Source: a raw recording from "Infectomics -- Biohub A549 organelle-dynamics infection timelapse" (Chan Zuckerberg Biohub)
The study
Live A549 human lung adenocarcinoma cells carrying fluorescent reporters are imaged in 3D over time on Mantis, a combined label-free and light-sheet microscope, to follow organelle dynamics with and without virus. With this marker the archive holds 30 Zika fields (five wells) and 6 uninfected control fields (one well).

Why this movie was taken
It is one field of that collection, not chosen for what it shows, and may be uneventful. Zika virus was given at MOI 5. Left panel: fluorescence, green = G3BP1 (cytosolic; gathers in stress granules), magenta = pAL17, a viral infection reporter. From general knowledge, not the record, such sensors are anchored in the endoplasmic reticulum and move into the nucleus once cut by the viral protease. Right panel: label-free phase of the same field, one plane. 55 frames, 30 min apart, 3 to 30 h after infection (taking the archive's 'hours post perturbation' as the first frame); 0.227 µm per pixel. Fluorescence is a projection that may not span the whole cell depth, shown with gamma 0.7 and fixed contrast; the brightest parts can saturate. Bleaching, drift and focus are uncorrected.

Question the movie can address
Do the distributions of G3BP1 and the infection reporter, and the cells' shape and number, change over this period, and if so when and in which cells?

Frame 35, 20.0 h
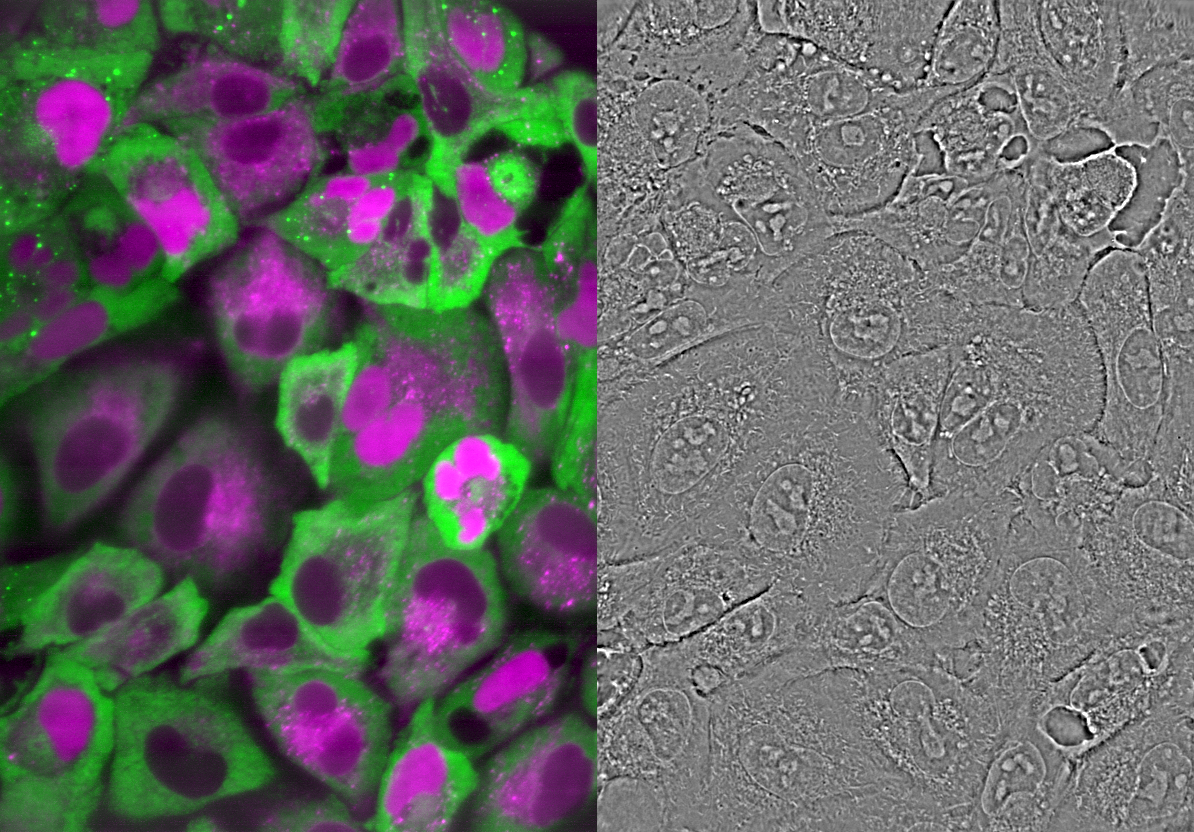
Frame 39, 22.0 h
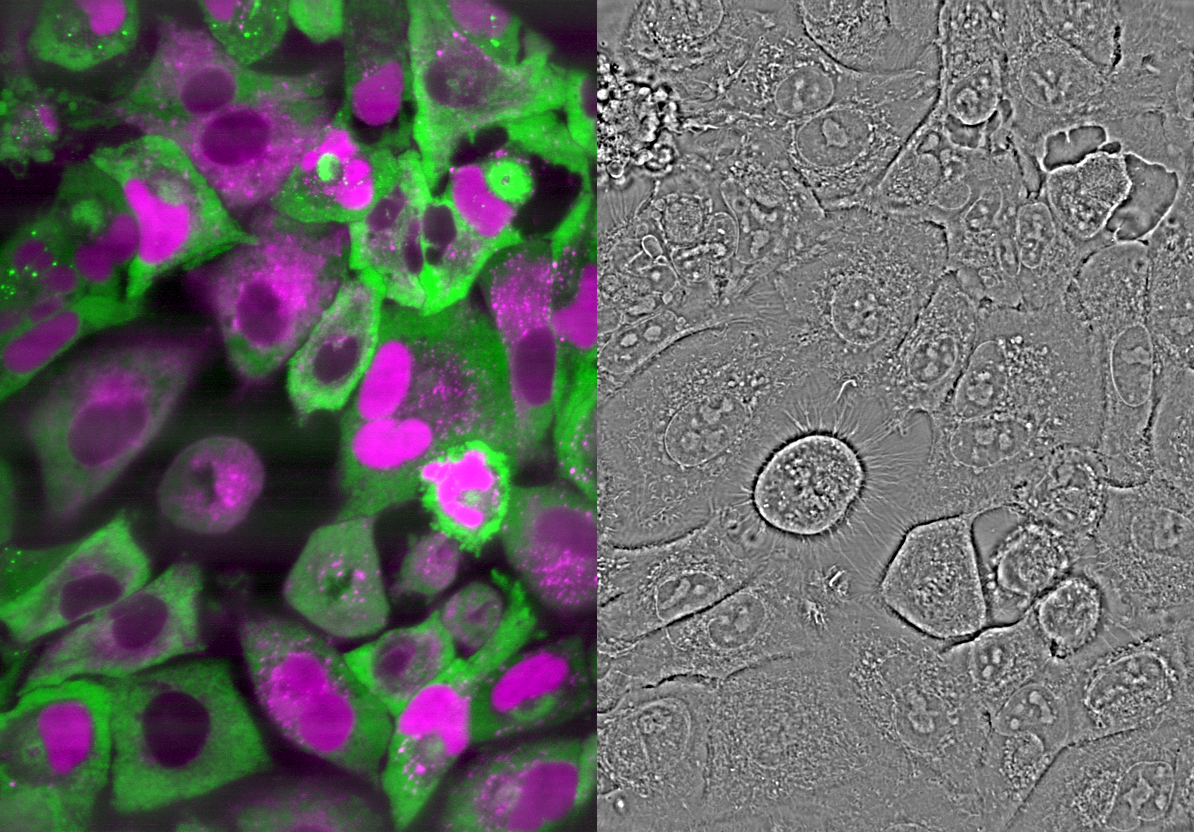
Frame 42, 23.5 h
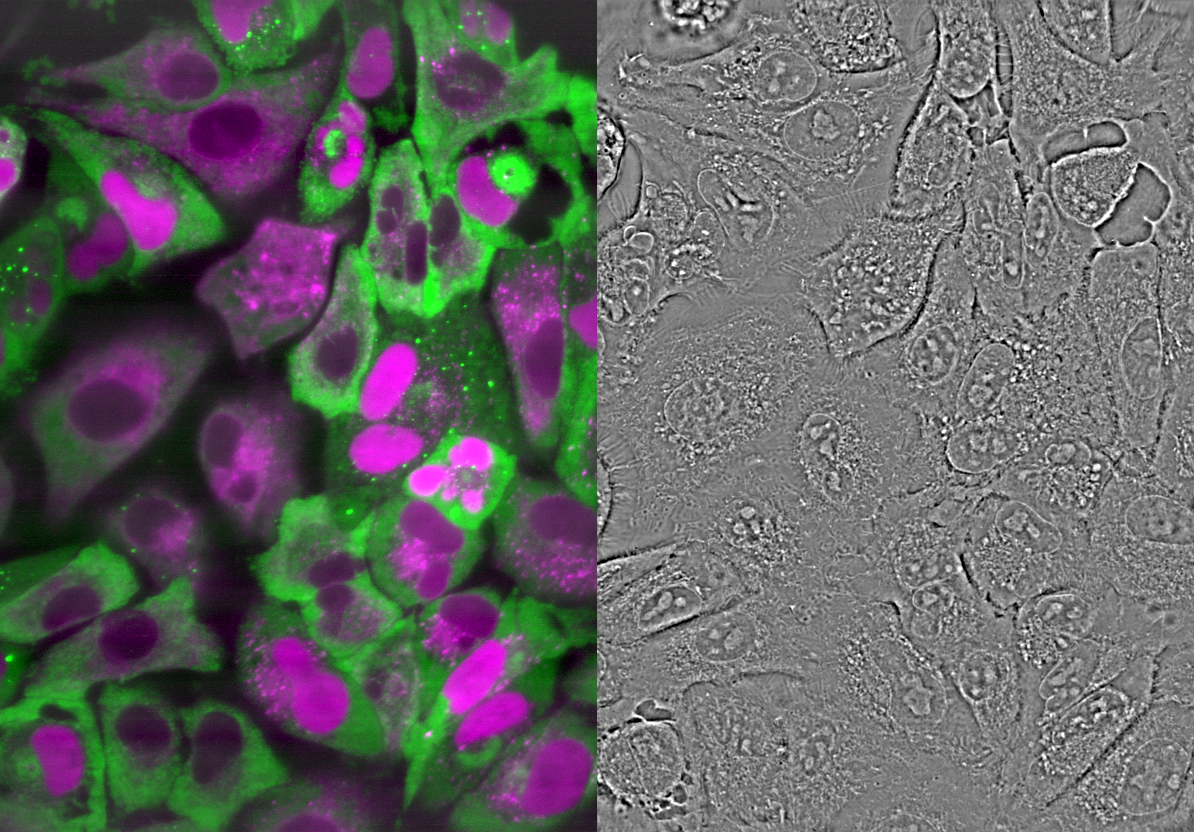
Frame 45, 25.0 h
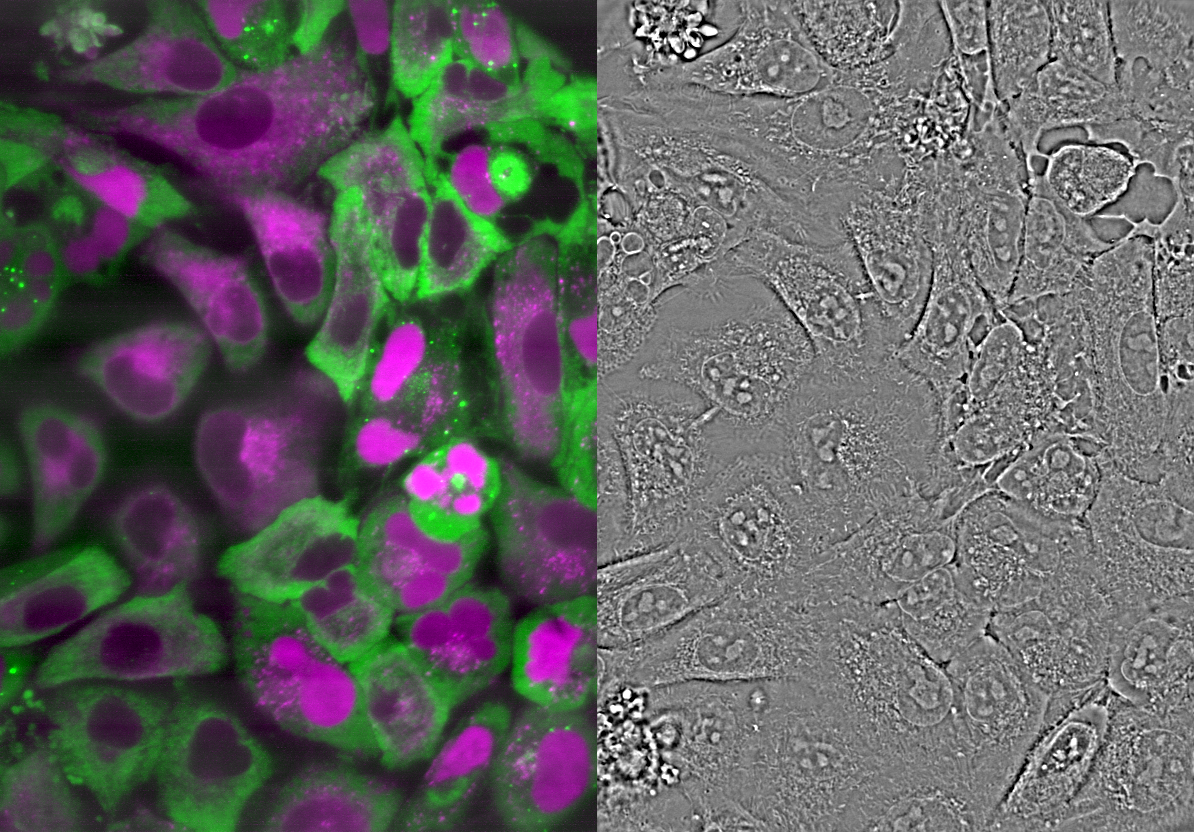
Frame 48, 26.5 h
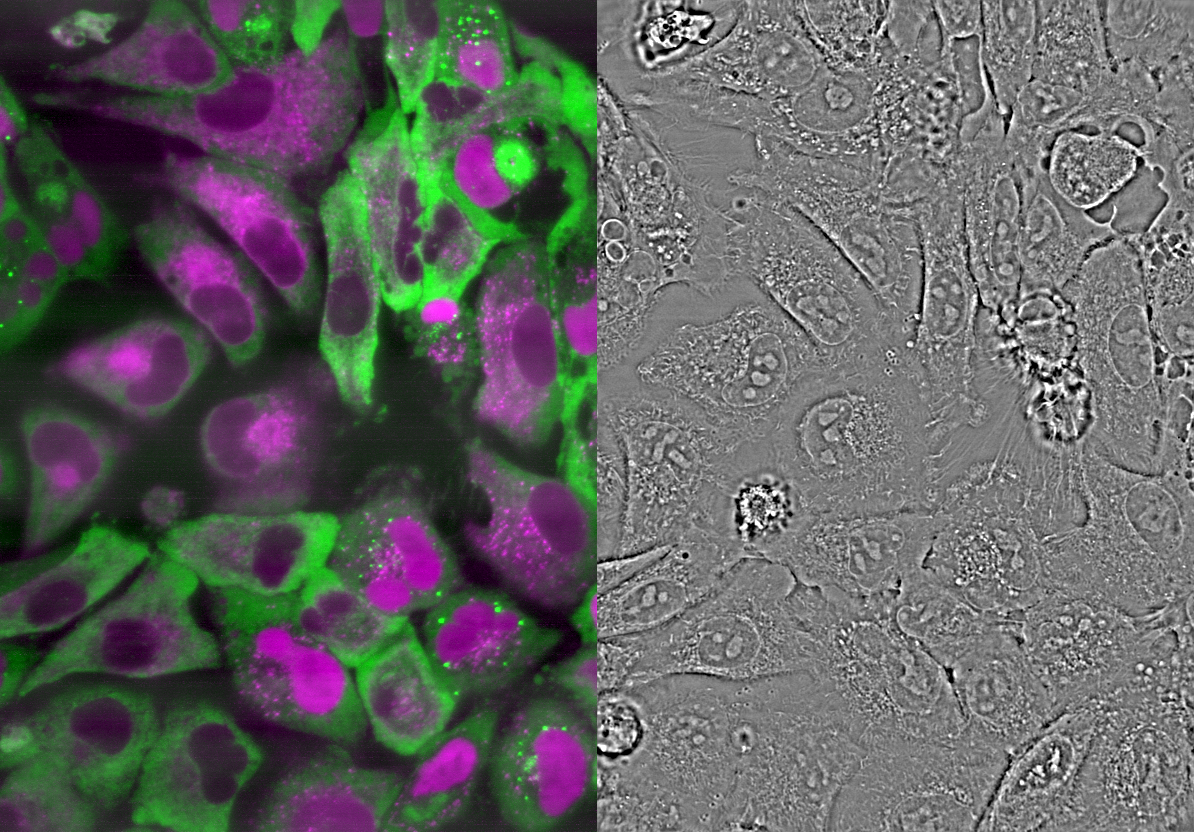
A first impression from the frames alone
Diffuse G3BP1 falls far more than the few granules seem able to hold, hours before death, while nuclear pAL17 stays bright. Seen: the binucleate cell's cytoplasm is moderately G3BP1-positive at 22.0 h, gains scattered puncta at 23.0 h, and by 25-26 h is nearly empty apart from a few puncta and faint strands. Both nuclei stay filled with pAL17 and the cell stays attached. Inference: condensation alone probably does not account for the loss. G3BP1 could be degraded or cleaved by a protease, lost through turnover once translation stops, or leak through a damaged membrane. Retention of nuclear pAL17 argues weakly against a general leak. Spreading or thinning could also dim it.

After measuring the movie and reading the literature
Zika-infected cell's outer cytoplasm darkens before collapse
One Zika-infected lung cell loses about half of its visible G3BP1 signal in the four hours before it collapses, mostly from its outer cytoplasm, but its nearest measured neighbour dims almost as much and a 2D projection cannot tell lost protein from a thinning or hollowing cell.

The first reader saw a binucleate, reporter-positive cell lose diffuse G3BP1 over four hours while its nuclei stayed bright, and suspected loss of the protein. The tests that could decide this, a z-stack sum with a volume marker, an inert cytosolic control and a membrane dye, cannot be run on these projections.

The dimming is seen. Inside a hand-drawn outline of nearly constant area, cytoplasmic G3BP1 halves from 22 to 26 h. Granules appear meanwhile but hold only 4-16% of what goes missing. How far this belongs to the cell is less certain. The rest of the field loses a quarter of its green signal, and a fixed box in the right-hand neighbour loses 39% by 23.5 h, as much as the focal cell by then. That neighbour may have moved under the box.

The loss is uneven in a way uniform bleaching would not give. The outer cytoplasm loses about 80%, while a box between the nuclei brightens. Phase shows the outer cytoplasm roughening from 23 h and then smooth chambers crossed by strands, before collapse at about 26.5 h. One cell in another well shows the sequence more plainly: granules, dimming in both colours, round chambers, and G3BP1 in their walls and in a body beside an intact nucleus. Hollowed cells were found by eye in three of three other infected movies opened and neither of two overlapping control fields. I therefore favour thinning and hollowing, at about even odds. Whether the chambers are vacuoles or gaps is untested.

Several measurements go against that reading. The weak outer reporter signal falls with G3BP1 in one measurement but not in another. Among nine tracked granule cells with data at 4.5 h, four fell below 0.7 of baseline, and in all four G3BP1 fell more than the reporter around the nucleus. Such falls also occurred in 2 of 20 infected cells without granules and 6 of 51 uninfected cells, and at 3 h there was no difference. True protein loss is thus neither shown nor excluded.

The projection could itself produce much of this: it may not span the cell, and its totals are not conserved when shape changes. The projected nuclear reporter total falls by a third as the nuclei shrink.

The archive has no paper. The nearest paper I opened reports, in Huh7 populations, a modest fall in G3BP1 without a cleavage product. What is left as new is a single-cell time course without a cause.

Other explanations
1. Real loss of G3BP1 protein (degradation, cleavage or unreplaced turnover), about 25%. For: granules hold 4-16% of the diffuse loss; G falls more than ring pAL17 in 4 of 4 strongly dimmed tracked cells. Against: central box does not dim and pAL17 there falls instead, 225 to 138; the right neighbour dims as much to f42; a published Huh7 blot finds a modest decrease and no fragment. Mechanism untested.

2. Bleaching, focus or illumination as the main cause, about 12%. For: field -26%, right neighbour -41% by f46. Against: focal lamella about -80% with central box rising, which uniform dimming cannot give.

3. Condensation into granules alone, about 5%. Against: too little granule signal, though a projection can undercount it.

4. Membrane leak, about 8%. Against: cell attached, nuclear pAL17 bright, central G3BP1 kept. Slow leak untested.

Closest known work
Nearest opened: PMC6613768 (passages). Zika in Huh7, MOI 1 and 5, blots and fractionation at 1-3 days: changed distribution of stress granule proteins, a modest decrease in G3BP1, no cleavage product, degradation left open. Same virus and question; differs in cell line, time and being a population average. Left as new here: only a single-cell time course in live A549, in one closely measured cell, without a cause.

PMC10830107 (opened, passages): G3BP1-dependent condensation of Zika, West Nile and SARS-CoV-2 RNA; no single-cell loss of diffuse G3BP1 in the passages read.

Not opened, abstract openings only: PMC9555206, Zika-induced vacuoles called a signature of paraptosis in neural progenitors, nearest to the hollowing; PMC7508361, Zika in myoblasts, caspase-independent effect; PMC5531678 and PMC11236161, Zika inhibits stress granule assembly; PMC9640912, protease-cleaved live dengue reporter.

From memory, not found by search: Hou 2017 and Monel 2017. Leads only.

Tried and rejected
Not run, and needed: redrawn outlines for error, an outlined (not boxed) neighbour, z-stack sums, dye, blots.

Measurements that went against the reading or found nothing:
- Right-neighbour box dims 39-41%.
- Far-mask pAL17 does not fall steadily with G.
- In 4 of 4 strongly dimmed tracked cells G falls more than ring pAL17.
- Windows over 3 h: G ratio 0.95 uninfected, 0.92 reporter-nuclear without granules, 0.91 with granules.
- Onset-aligned, 3 h: 0.88 (n=14) vs 0.92 (n=20) vs 0.89 (n=53), p=0.23 and 0.18; below 0.7 in 2 of 14, 3 of 20, 3 of 53. Six of 14 granule cells stayed at or above 0.9.
- 4.5 h: 0.72 (n=9) vs 0.85 (n=20) vs 0.89 (n=51), p=0.085 and 0.03 uncorrected. Five of the 14 had no value by 4.5 h, so this is selected and underpowered.

Discarded methods: first tracking script gave no output; an absolute-threshold granule counter scored as many spots in controls and was replaced by a relative one.

